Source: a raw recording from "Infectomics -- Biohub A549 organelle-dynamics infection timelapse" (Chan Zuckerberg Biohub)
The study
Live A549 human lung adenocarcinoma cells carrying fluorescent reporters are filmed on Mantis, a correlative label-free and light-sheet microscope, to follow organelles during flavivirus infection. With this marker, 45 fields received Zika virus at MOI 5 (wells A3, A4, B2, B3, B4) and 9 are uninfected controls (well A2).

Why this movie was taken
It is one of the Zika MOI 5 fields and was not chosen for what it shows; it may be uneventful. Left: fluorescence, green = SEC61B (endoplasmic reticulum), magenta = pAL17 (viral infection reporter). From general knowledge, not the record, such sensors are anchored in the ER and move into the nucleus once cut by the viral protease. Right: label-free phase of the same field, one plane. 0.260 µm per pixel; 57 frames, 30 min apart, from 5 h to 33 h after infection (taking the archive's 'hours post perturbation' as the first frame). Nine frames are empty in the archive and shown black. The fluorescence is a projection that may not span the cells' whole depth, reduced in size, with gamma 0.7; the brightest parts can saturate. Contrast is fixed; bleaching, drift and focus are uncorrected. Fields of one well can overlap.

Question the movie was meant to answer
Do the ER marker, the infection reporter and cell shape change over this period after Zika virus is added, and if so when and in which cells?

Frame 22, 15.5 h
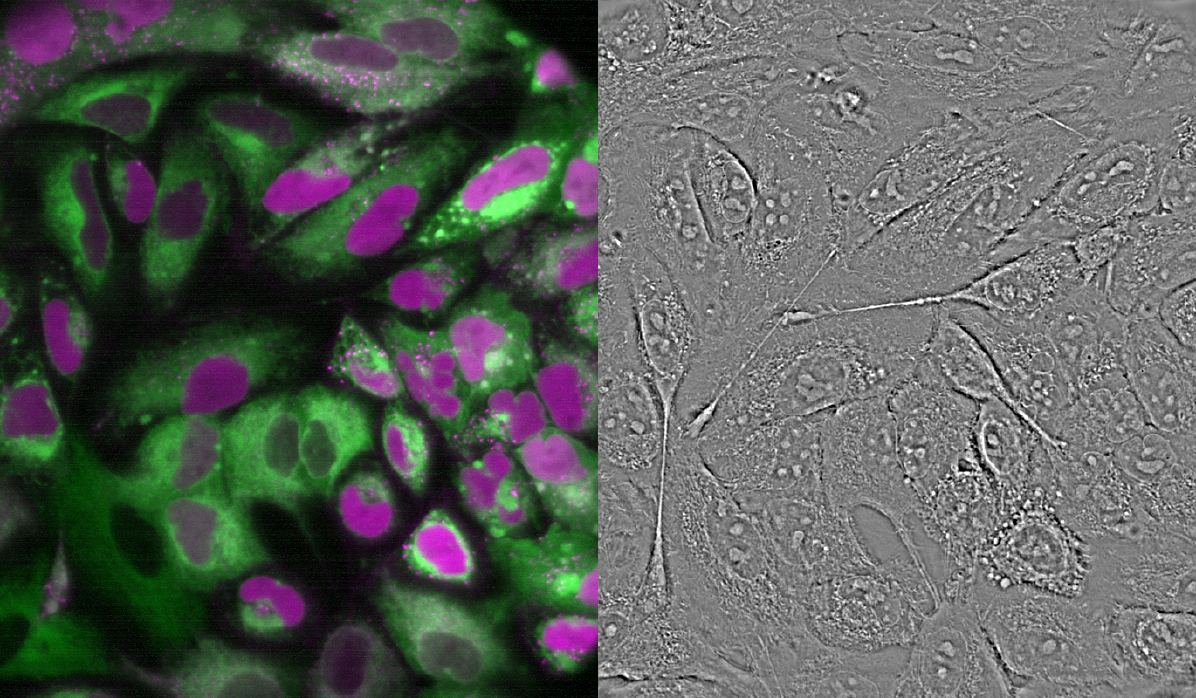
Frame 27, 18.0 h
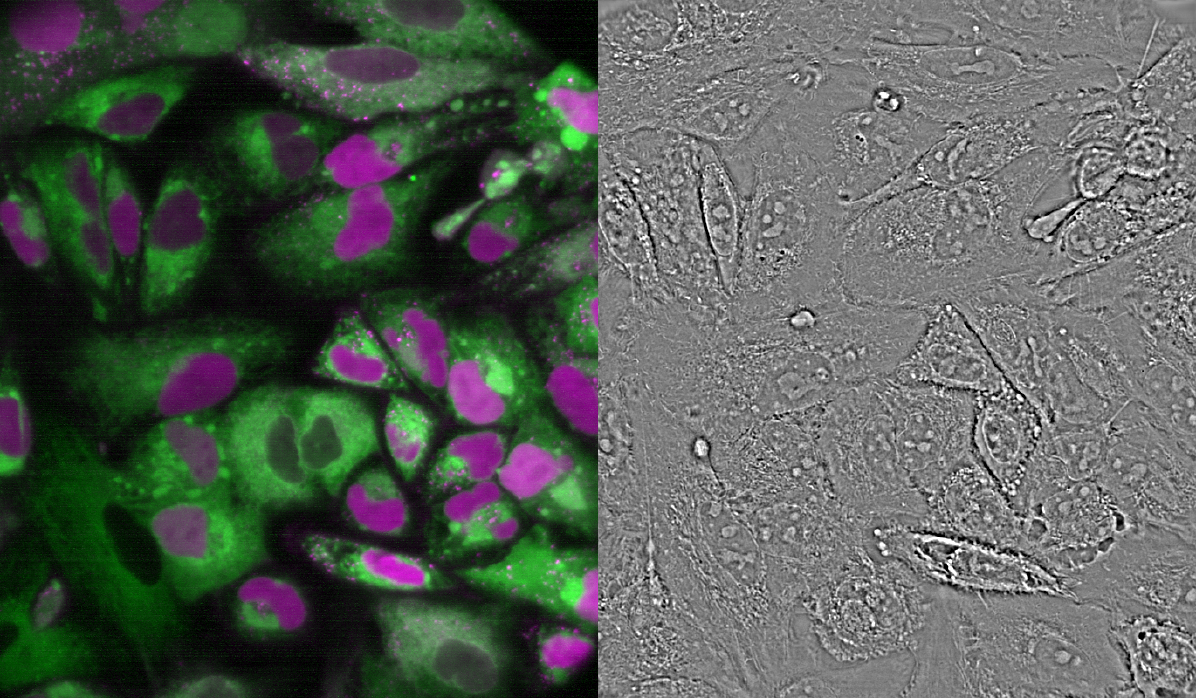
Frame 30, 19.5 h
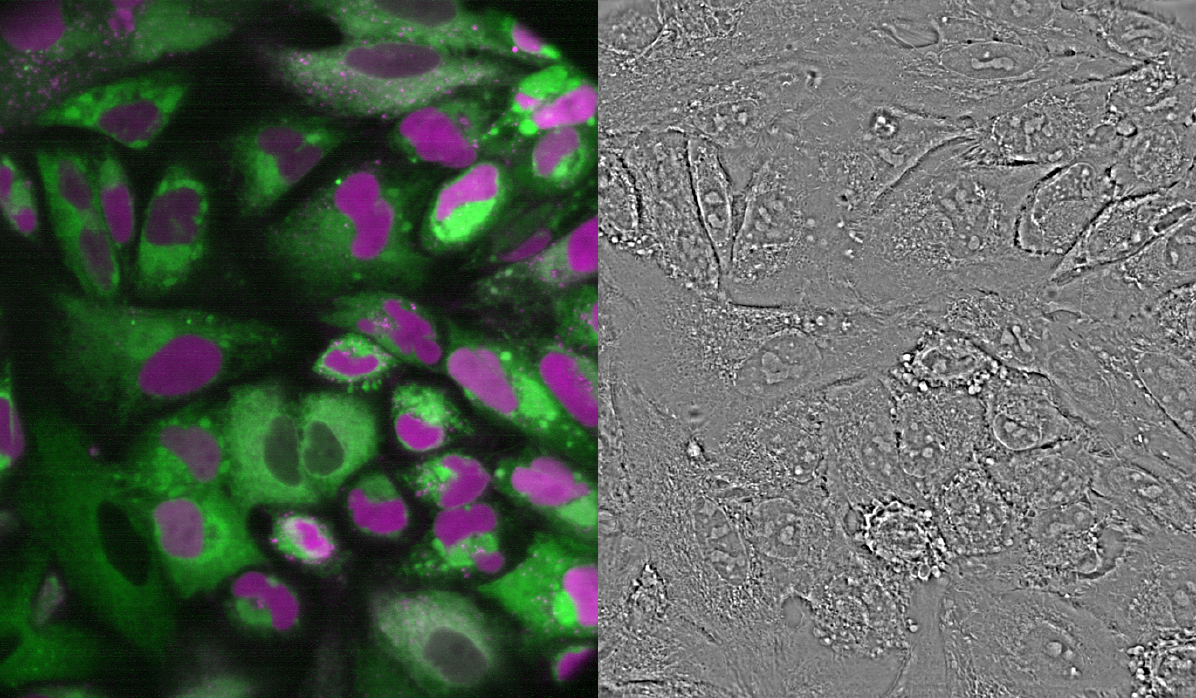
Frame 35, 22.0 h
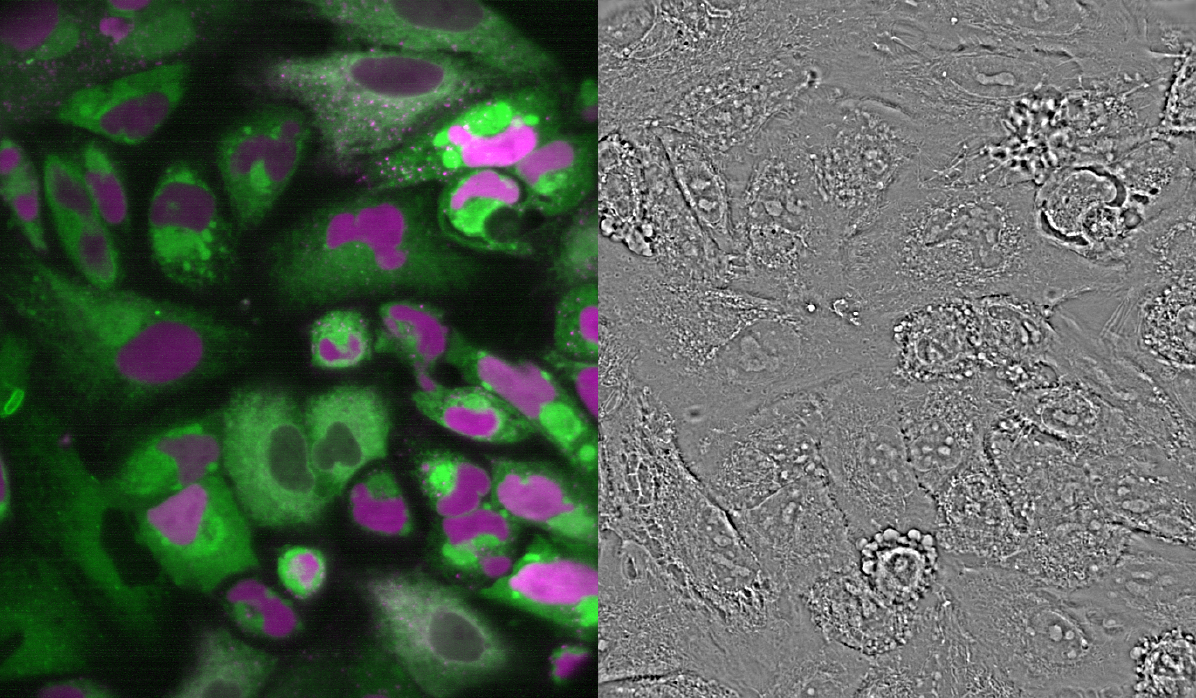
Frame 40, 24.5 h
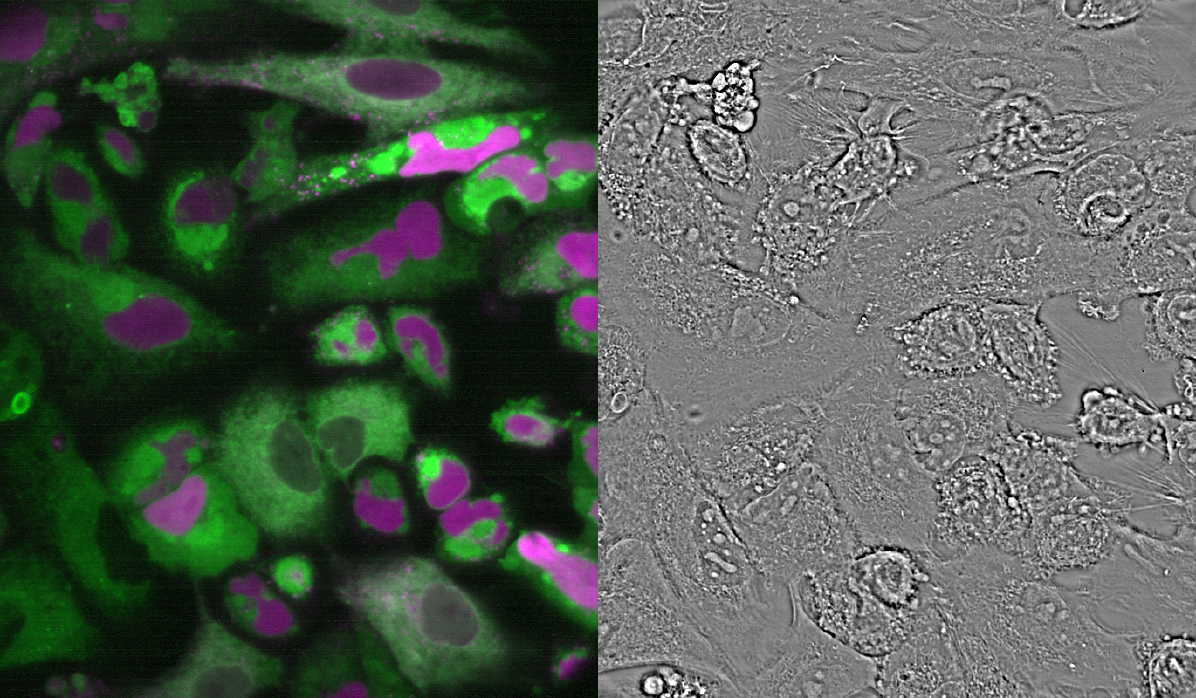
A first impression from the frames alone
A dense SEC61B mass stays compact through mitosis and goes mainly to one daughter. Seen: the mother holds a dense SEC61B mass against its reporter-filled nucleus. At 17.0 h the nuclear reporter has mixed through the cell, but the mass is still compact along one side. At 18.5-19.0 h the larger daughter has a similar mass indenting its new nucleus, while the smaller daughter shows much less. Known: ordinary ER is normally reorganised and shared between daughters at mitosis. Inference: a virus-remodelled ER body may resist mitotic dispersal and be inherited unequally, so that division passes on an uneven replication load. The larger daughter later fragments by 32.0 h. It is one division sampled every 30 min, and rapid rebuilding after division is not excluded.

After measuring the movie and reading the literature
Infected cells often split their ER mass unevenly
In four of six divisions of Zika-infected lung cells that held a dense lump of endoplasmic reticulum, the lump ended up clearly more in one daughter than the other, but whether it stays whole during division and whether the virus causes this remain untested.

What could not be tested comes first. No movie here samples mitosis faster than every 30 min or in 3D, no viral component was imaged, and no uninfected cell with a comparable ER mass was found dividing. Viral cause and unbroken persistence are therefore untested.

What is seen: the cell carries a cleaved reporter in its nucleus and a dense SEC61B body pressed against it, which condensed from bright perinuclear ER between about 10.5 and 15 h. Phase shows condensed chromosomes at 17.0 h and a plate at 17.5 h; two nuclei refill with reporter by 19.0 h.

"Stays compact" is too strong. The mass is one body at 17.0 h, a granular patch at 17.5 h and several clumps at 18.0 h. Its bright share of ER signal dips from 0.4-0.5 to 0.27, then returns to 0.41. Total imaged signal drops threefold at the same time, so the projection, which may not span a rounded cell, probably causes much of the dimming; it does not readily explain an imbalance that persists after respreading.

The uneven split is solid in this cell. The larger daughter holds 89-93% of the excess SEC61B, against 69-77% of the reporter and 65-71% of the area. Fate does not follow: both sisters break up at about 31.5-32 h.

Across four infected movies, 4 of 6 mass-bearing divisions were clearly unequal. In the other two, both daughters had a mass. These were divisions noticed by eye. In five measured ones the favoured daughter's excess share beats its reporter share by 0.11-0.26; in five divisions without a compact mass, three of them uninfected, the figure is 0.03-0.11. One infected case is thus no different from the highest comparison.

Dense ER lay to one side during chromosome condensation in 5 of 6 divisions, but one B4 cell nearly dispersed its mass and the A4 cell showed no discrete mass in the next frame. Rapid, uneven rebuilding remains a serious rival. One polar mass went to that pole's daughter and one lateral mass was shared, which suggests but does not show a role for position.

The nearest paper opened, PMC10754076, describes Zika's perinuclear ER compartments, and the passages read say nothing of mitosis. Six searches found no account of it. What is left as new is a preliminary description of uneven inheritance; that sisters receive different replication loads is unshown.

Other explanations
1. Dispersal and fast rebuilding, uneven between sisters. For: loose and dim mass at f26-27, near dispersal in B4-1 and A4, small sister's share rising afterwards. Against: asymmetric dense ER during chromosome condensation in 5 of 6. About 0.3 as the main explanation.

2. Unequal cell size alone. For: the larger daughter has about 70% of area and reporter. Against: its mass share is 89-93%, and the share exceeds the reporter share in 5 of 5 measured infected divisions, one no more than a comparison pair. About 0.1.

3. Focus or projection depth hiding mass in the smaller daughter. For: imaged green drops threefold at f27, and the depth may not be fully covered. Against: imbalance persists after respreading, both nuclei in view. About 0.05.

4. SEC61B overexpression making organised smooth ER without virus. For: a high-expressing cell. Against: bright uninfected cells keep reticular ER in the frames viewed. Not properly tested: one control well. About 0.1 for the mass's origin.

5. Ordinary perinuclear ER asymmetry at mitosis. For: an early division without a compact mass gives 0.11, equal to the weakest infected case. About 0.1.

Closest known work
Nearest, opened by keyword passages, not in full: PMC10754076. Flaviviruses including Zika gather host ER into perinuclear main replication compartments enriched in NS proteins and dsRNA, forming from about 16 h in HeLa. Same: a dense perinuclear ER body in Zika-infected cells. Differs: it says division of the compartments themselves is rarely recorded; the passages returned contain nothing on mitosis or daughter cells. Left as new: what happens to such a body when the cell divides.

PMC9640912 (opened by keyword passages): live ER plus protease reporter during dengue infection. Similar assay, no passage on mitosis returned.

PMC13337110 (abstract only): normal ER is redistributed at mitosis through RTN4 so that inheritance is symmetric; no virus in the abstract.

PMC4554919 (abstract only): symmetric and asymmetric ER partition depends on astral microtubules in fly tissue; developmental, not viral.

PMC7708840 and PMC11915877 (abstracts only): Zika, or JEV NS1, condenses central ER; no mention of division in the abstracts.

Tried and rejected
Empty or repeated frames: no empty frame in f22-30. Saturation: affects the larger daughter only and works against the claim. Size asymmetry: compared with reporter and area shares. Excess share was computed at 1.25, 1.5 and 2x background: the infected pairs keep the same direction; the 2x value is uninformative where there is little excess (0.0 in two comparison pairs). Differential death of sisters: rejected, both break up at 31.5-32 h. In infected pairs the first outline was the visibly richer daughter, so comparison pairs were also read for whichever daughter was favoured. The A4 pair was left out of the numbers because one daughter is clipped. Well B3 was not opened.

